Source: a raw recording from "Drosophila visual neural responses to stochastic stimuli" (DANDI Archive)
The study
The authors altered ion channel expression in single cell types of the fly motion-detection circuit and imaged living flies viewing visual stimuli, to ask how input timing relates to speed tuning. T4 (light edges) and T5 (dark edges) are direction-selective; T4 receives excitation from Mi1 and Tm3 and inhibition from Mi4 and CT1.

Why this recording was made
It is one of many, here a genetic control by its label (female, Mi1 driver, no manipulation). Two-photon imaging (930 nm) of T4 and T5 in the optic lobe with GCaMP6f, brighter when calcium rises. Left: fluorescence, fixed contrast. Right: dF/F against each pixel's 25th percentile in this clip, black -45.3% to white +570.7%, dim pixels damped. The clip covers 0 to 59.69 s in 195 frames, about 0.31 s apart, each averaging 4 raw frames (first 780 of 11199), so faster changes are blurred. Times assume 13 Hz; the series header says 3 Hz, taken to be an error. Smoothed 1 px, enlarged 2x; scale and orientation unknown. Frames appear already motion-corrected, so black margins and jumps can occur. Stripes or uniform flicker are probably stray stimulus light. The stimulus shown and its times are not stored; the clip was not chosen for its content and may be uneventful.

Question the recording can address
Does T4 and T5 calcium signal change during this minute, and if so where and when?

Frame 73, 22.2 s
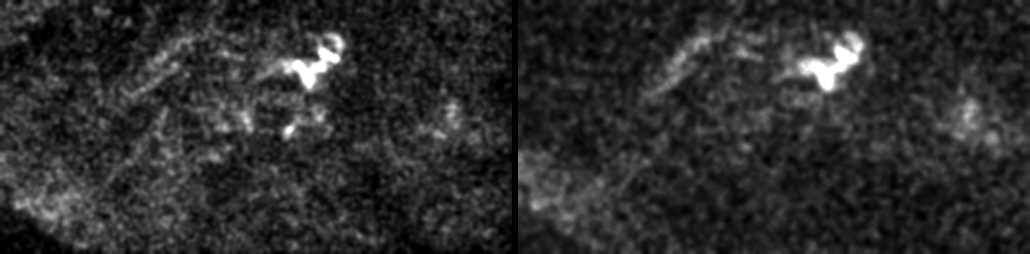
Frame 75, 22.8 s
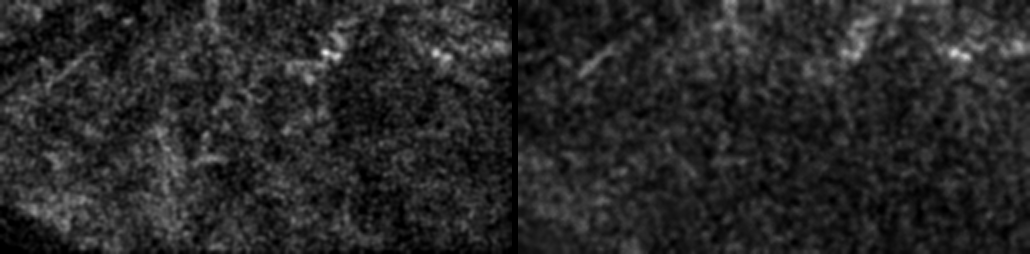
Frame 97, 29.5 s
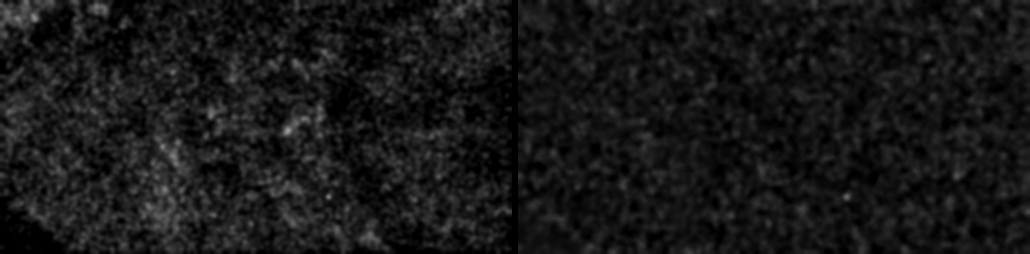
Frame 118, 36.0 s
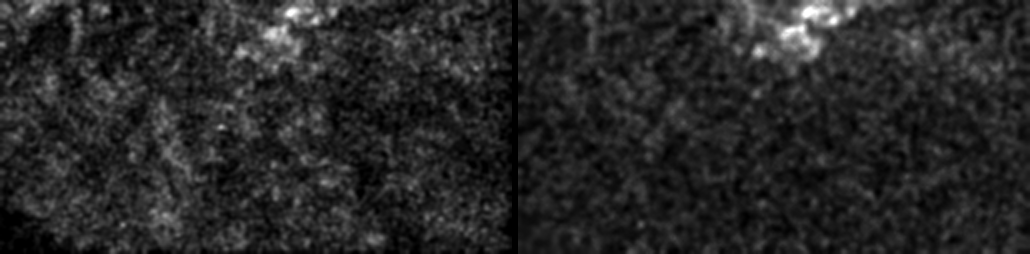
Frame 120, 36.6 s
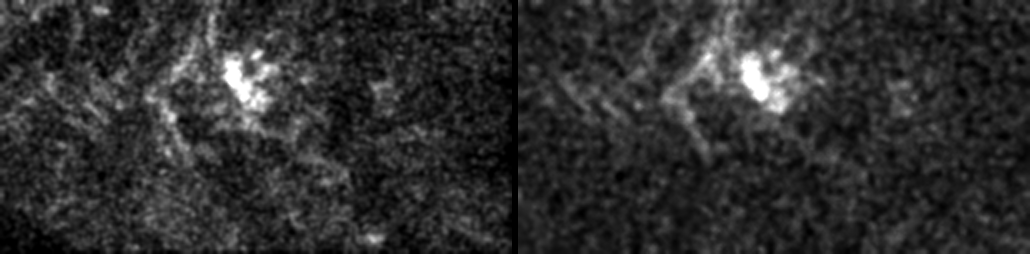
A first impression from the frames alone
A border patch rises with the third and fifth waves, which run in opposite directions, but not clearly with the others. The frames show this patch raised at 22.2 s (outward wave) and 48.6 to 49.2 s (inward wave), with no comparable rise at 10.2 to 10.5, 36.6 to 37.2 or 57.5 to 58.5 s. It therefore follows wave identity and not wave direction. If stray glow is read correctly, waves three and five are the dark-edge pair. It is established that T5 dendrites of all direction subtypes share the first lobula layer, while their axon terminals are sorted by direction in the lobula plate. A diffuse patch driven by dark edges of either direction is what pooled T5 dendrites would give. That identity is a guess.

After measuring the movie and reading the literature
A border patch answers only to darkening waves
In one fly's visual brain, a hazy patch at the tissue edge brightened in both of the two activity waves that came with falling screen glow, although those waves ran in opposite directions, and in none of the three that came with rising glow, as the dendrites of dark-edge motion cells would.

The two tests that would settle this, aligning the recording to its stimulus record and registering the plane to anatomy, cannot be run here. What follows is a measured pattern in one fly with an inferred cause.

T4 and T5 cells report moving light and dark edges. Their terminals share direction-sorted lobula plate layers, but T4 dendrites sit in the medulla and T5 dendrites in one lobula layer. A lobula plane should therefore follow dark edges of either direction.

The border patch does so. It rose by about 87% and 79% in two waves, at 22 and 49 s. Those waves moved at -74 and +70 px/s, so they were opposite; the three other waves moved at -64, +74 and -62 px/s. Screen glow fell across the two responding waves and rose across the other three, though the last rests on one frame. The count is 2 of 2 against 0 of 3. After glow subtraction the rises are 28 grey levels against 4 or fewer. Among 25 possible subsets of waves, the pair 22+48 s gives the largest exclusive compartment and its light complement the second largest, a test made after the patch was known.

Several measurements speak against the reading or weaken it. The neighbouring tract's pattern correlation drops in both events below any frame outside the waves, and outside waves the patch correlates 0.39 with such drops. The image shifts about one pixel in the second event. The patch shows a late 23% rise in one light wave and a small rise at the start of the clip. No reversing travel was resolved inside it. None of five other movies has a comparable dark-only patch. Two have light-preferring border bands, but one of these also answers dark waves.

Processing is an unlikely source. The rise is present in the fluorescence panel as well as the dF/F panel, so the percentile baseline did not make it, and one-pixel smoothing cannot make a patch this broad. Averaging four frames hides fast travel. The excerpt is 780 of 11,199 raw frames, so each dark direction appears once.

Pooled T5 dendrites remain the best account, about 65%; T5 cell bodies or neurites are the main rival. The nearest paper opened, PMC8371135, already shows T5 signals in the lobula following dark and not light bars. The source paper's full text was unavailable. The observation is real, and ordinary.

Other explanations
1. T5 cell bodies or neurites at the border, not dendrites, about 18%. For: border position, fibres leading towards it. Against: broad and diffuse, no round bodies. Not testable without anatomy.
2. Stimulus coverage or another stimulus difference between the two wave pairs, about 9%. For: no stimulus record. Against: dark and light waves of the same direction cross the same core at similar speed.
3. Axial movement, about 5%. For: tract correlation in both events is lower than in any frame outside the waves, and a 0.39 correlation outside them. Neighbouring activity also lowers that correlation, and this was not separated. Against: tract brightness hardly changes, the rise is confined, and lateral shift is small at 22 s. It could add to the size of either event.
4. Chance pairing of two unrelated events, about 2%. With 2 events, picking the dark pair out of 5 waves has a 1 in 10 chance if any pair were equally likely; the timing within waves makes it less.
5. Stray light, about 1%. Against: subtraction leaves 28 grey levels.

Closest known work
Nearest: PMC8371135 (opened). GCaMP6f in T5 imaged in the lobula, where Tm9 terminals meet T5 dendrites of four subtypes; T5 responded to OFF and not ON bars (41 ROIs, ten flies). Same: OFF-only signal at the dendrite site. Differs: bars and gratings, identified plane, T5 with Tm9. Left as new: only that one unregistered plane of a T4+T5 recording shows such a compartment in two oppositely directed waves.
PMC7069908 (opened): T4 ON and T5 OFF edge selectivity, dendrite sites, direction-sorted terminals. Same principle; review.
PMC5582866 (opened): tuning of T4/T5 by layer, ON and OFF edges. Differs: recorded in the lobula plate.
PMC13211874 (opened): edges in four directions used to select T4/T5 terminals by polarity and direction. Differs: terminals.
PMC6338461 (not opened): ON/OFF connectome.

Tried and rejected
Stray light as cause. Movement as main cause, judged unlikely but not excluded. Travel inside the patch that reverses with direction: not resolved. A similar dark-only patch in five other movies: none (largest 848 px against 6,132 px found here by the same detector). ON-only area fractions from a check are not used, because sustained glow inflates them. A diagonal strip that looked dark-only in the map responded more to light waves when measured and was dropped.

